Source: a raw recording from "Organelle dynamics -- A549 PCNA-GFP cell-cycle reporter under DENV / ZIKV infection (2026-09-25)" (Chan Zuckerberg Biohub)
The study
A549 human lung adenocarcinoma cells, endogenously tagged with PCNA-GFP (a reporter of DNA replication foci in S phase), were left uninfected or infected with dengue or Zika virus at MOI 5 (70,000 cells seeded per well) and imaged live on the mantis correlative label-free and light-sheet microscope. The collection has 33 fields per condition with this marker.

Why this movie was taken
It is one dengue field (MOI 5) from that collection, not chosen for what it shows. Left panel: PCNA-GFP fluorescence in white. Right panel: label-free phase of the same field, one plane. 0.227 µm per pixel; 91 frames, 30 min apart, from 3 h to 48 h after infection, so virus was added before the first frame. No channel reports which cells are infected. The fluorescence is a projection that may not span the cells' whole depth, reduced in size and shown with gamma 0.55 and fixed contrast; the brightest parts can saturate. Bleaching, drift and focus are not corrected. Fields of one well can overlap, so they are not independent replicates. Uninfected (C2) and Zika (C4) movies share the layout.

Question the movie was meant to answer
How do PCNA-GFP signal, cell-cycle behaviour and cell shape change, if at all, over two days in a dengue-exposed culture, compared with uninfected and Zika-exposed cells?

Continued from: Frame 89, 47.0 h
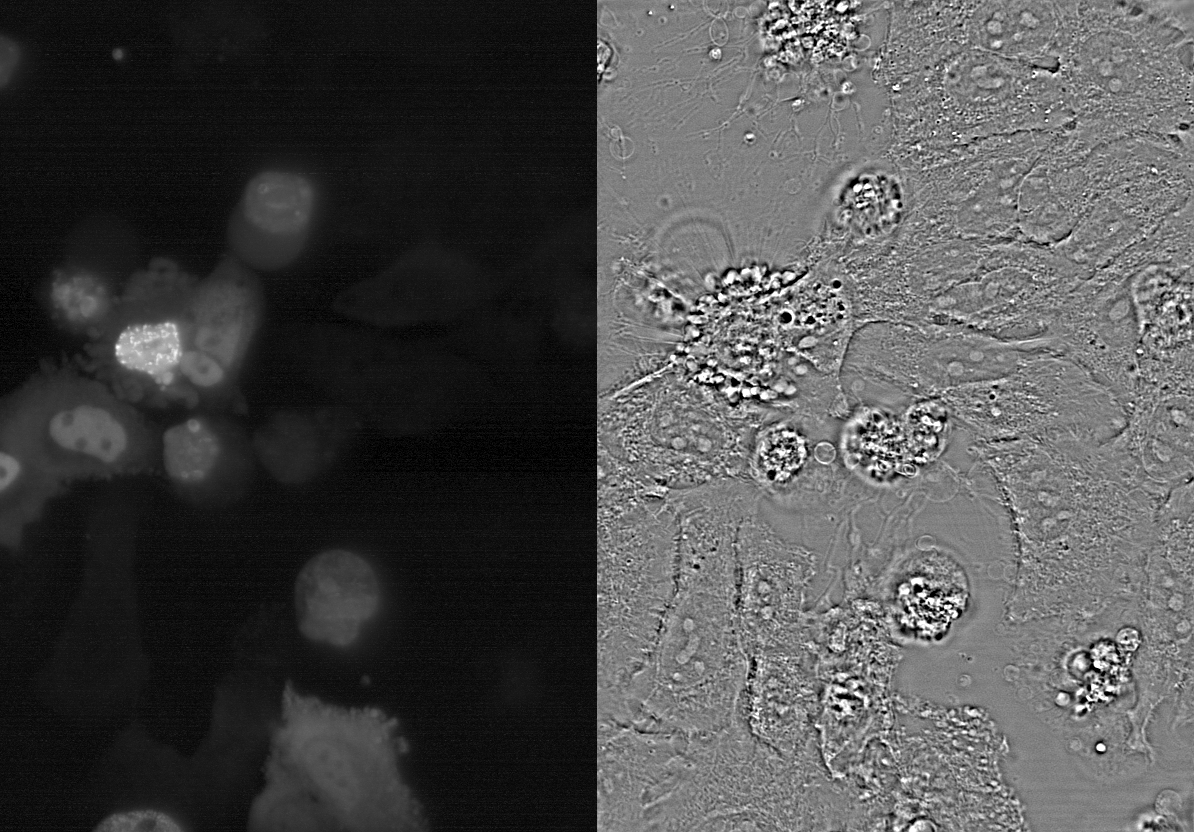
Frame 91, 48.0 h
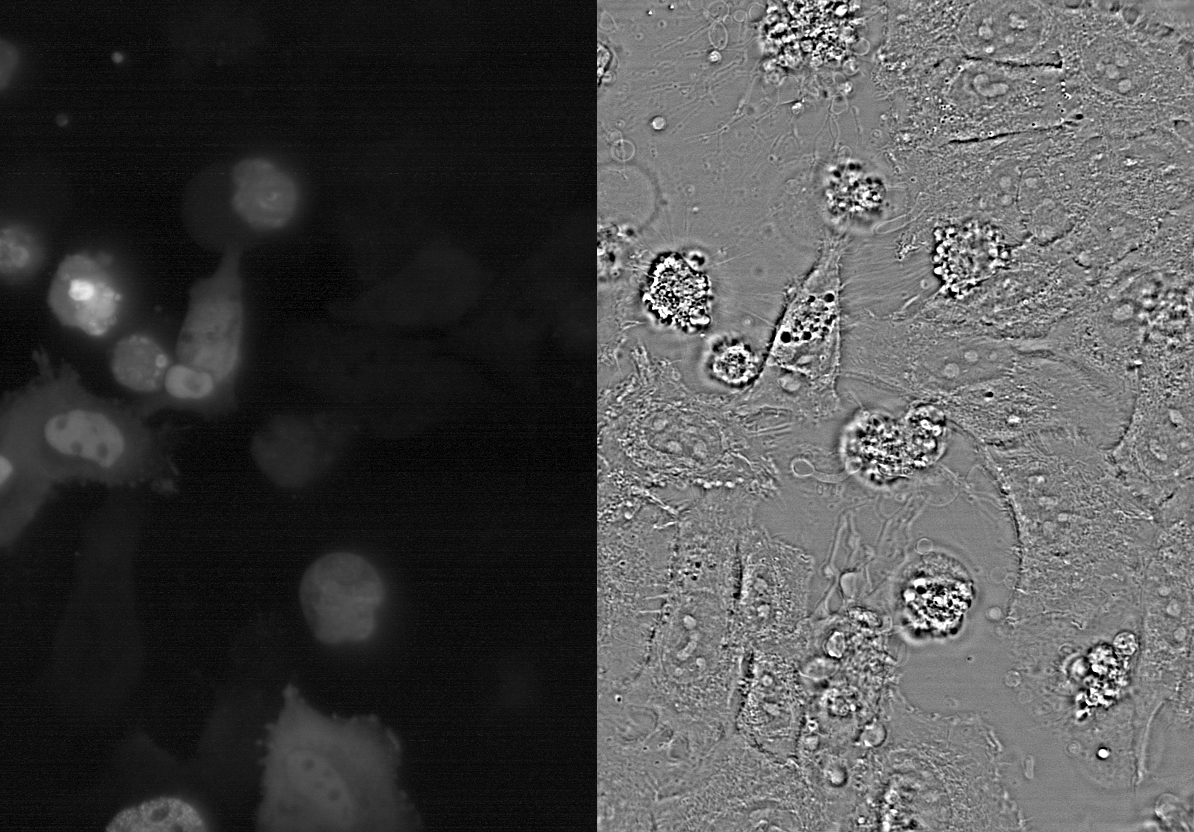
Apoptosis completes quickly in the edge cell. Its shrunken nucleus breaks into several smooth PCNA bodies by 47.5 h, and by 48.0 h the cell is a compact, detached ball with one bright body in PCNA-filled cytoplasm. This confirms the death reading: mitosis would not leave separate nuclear pieces. The vacuole-bearing neighbour it had overlain survives and tapers toward an adjacent corpse, but with two unequal PCNA-filled nuclear bodies: the smaller stays bright while the larger is barely distinct from the cytoplasm, as if its envelope leaks. That cell is alive but damaged.

The respreading lower-edge cell shows clearer nucleoli but still weak nuclear PCNA contrast, fitting slow re-import or a leaky nucleus. Another nucleus at that edge holds fine foci, so S phase persists. A weakly labelled cell retracts into a densely blebbed mass by 48.0 h, in mitosis or early death; the movie ends before this resolves.

Over two days, cycling continued while deaths accumulated, first at 19.5 h and steadily from about 27 h. Attributing them to dengue in any one cell requires an infection marker.

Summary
PCNA-GFP reports the cell cycle: it is diffuse in G1 and G2, gathers into foci where DNA replicates, and fills the cell when the nuclear envelope breaks down at mitosis. These A549 cells kept cycling in the presence of virus. An S-phase cell finished by 8.0 h and divided by 10.0 h. Two probable sisters entered S together at 7.0 h, finished at about 18.0 and 21.0 h, and divided at about 25 h. One newborn from the 10.0 h division entered S about 9 h after birth; the other lost nuclear containment at 14.5–15.0 h and began S only at 24.5 h. Both died, at 32.5 and 27.5 h.

Two labelled corner cells died first, at 19.5 h, and labelled cells died repeatedly from 27.0 h: blebbing, condensed or fragmented nuclei, then blistered, rounded corpses. These features fit apoptosis, and it struck cells in G1, S and G2 and just after mitosis. Several cells became vacuolated around 32.5–39.5 h and recovered. Replication and mitosis continued to 44–47 h, and S-phase foci were still present at 48.0 h.

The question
Cell-cycle behaviour shows no dengue-specific block. In uninfected fields, two cells took about 16.5–17 h in S and 3–4.5 h in G2, and two newborn sisters waited about 18.5 and 27 h before S, so the S phases of about 9–15 h and long G1s here are not abnormal by that small sample. PCNA patterns follow the same sequence in all conditions. Survival differs: by eye, three uninfected fields ended as largely spread layers with at most one corpse each, whereas this field, a second dengue field and a Zika field each held about six or more. In the Zika field few bright living nuclei remained by 48 h. This suggests virus-associated death with continued cycling of survivors, but fields are few, one well per condition, and infection is unmarked. Vacuole-like bodies also appeared in uninfected cells. PCNA lost nuclear confinement in many dying cells, so diffuse signal alone does not mean mitosis. Overall brightness is not interpretable, because bleaching and focus are uncorrected.

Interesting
1. The probable sisters had unequal G2 phases, about 3.5 and 7 h, and both daughters of the slower one collapsed together at 27.0 h. Inherited DNA damage or an unresolved bridge could explain this. The timing is fairly secure, the cause a guess. Track many sister pairs with 53BP1 and p21 reporters, with and without virus.

2. The newborn that probably ruptured its nucleus entered S about 5 h after its sister and died about 3 h later. But the intact sister died too, uninfected sisters can enter S about 9 h apart, and fragmented nuclei also occur in an uninfected field, so neither rupture nor virus need be the cause. Test with an NLS reporter, a cGAS rupture marker and lamin rescue.

3. The edge cell lost its foci by 39.5 h, regained them by 41.5 h without dividing, lost them again by 46.5 h and died. An uninfected cell did much the same, with even PCNA from 14.5 to 20.0 h, then new foci and no division by 48 h, so this is not specific to dengue. Re-replication after a skipped mitosis is attractive; a checkpoint pause or repair could also fit. EdU pulses, a geminin/Cdt1 reporter, DNA content and γH2AX would separate these.

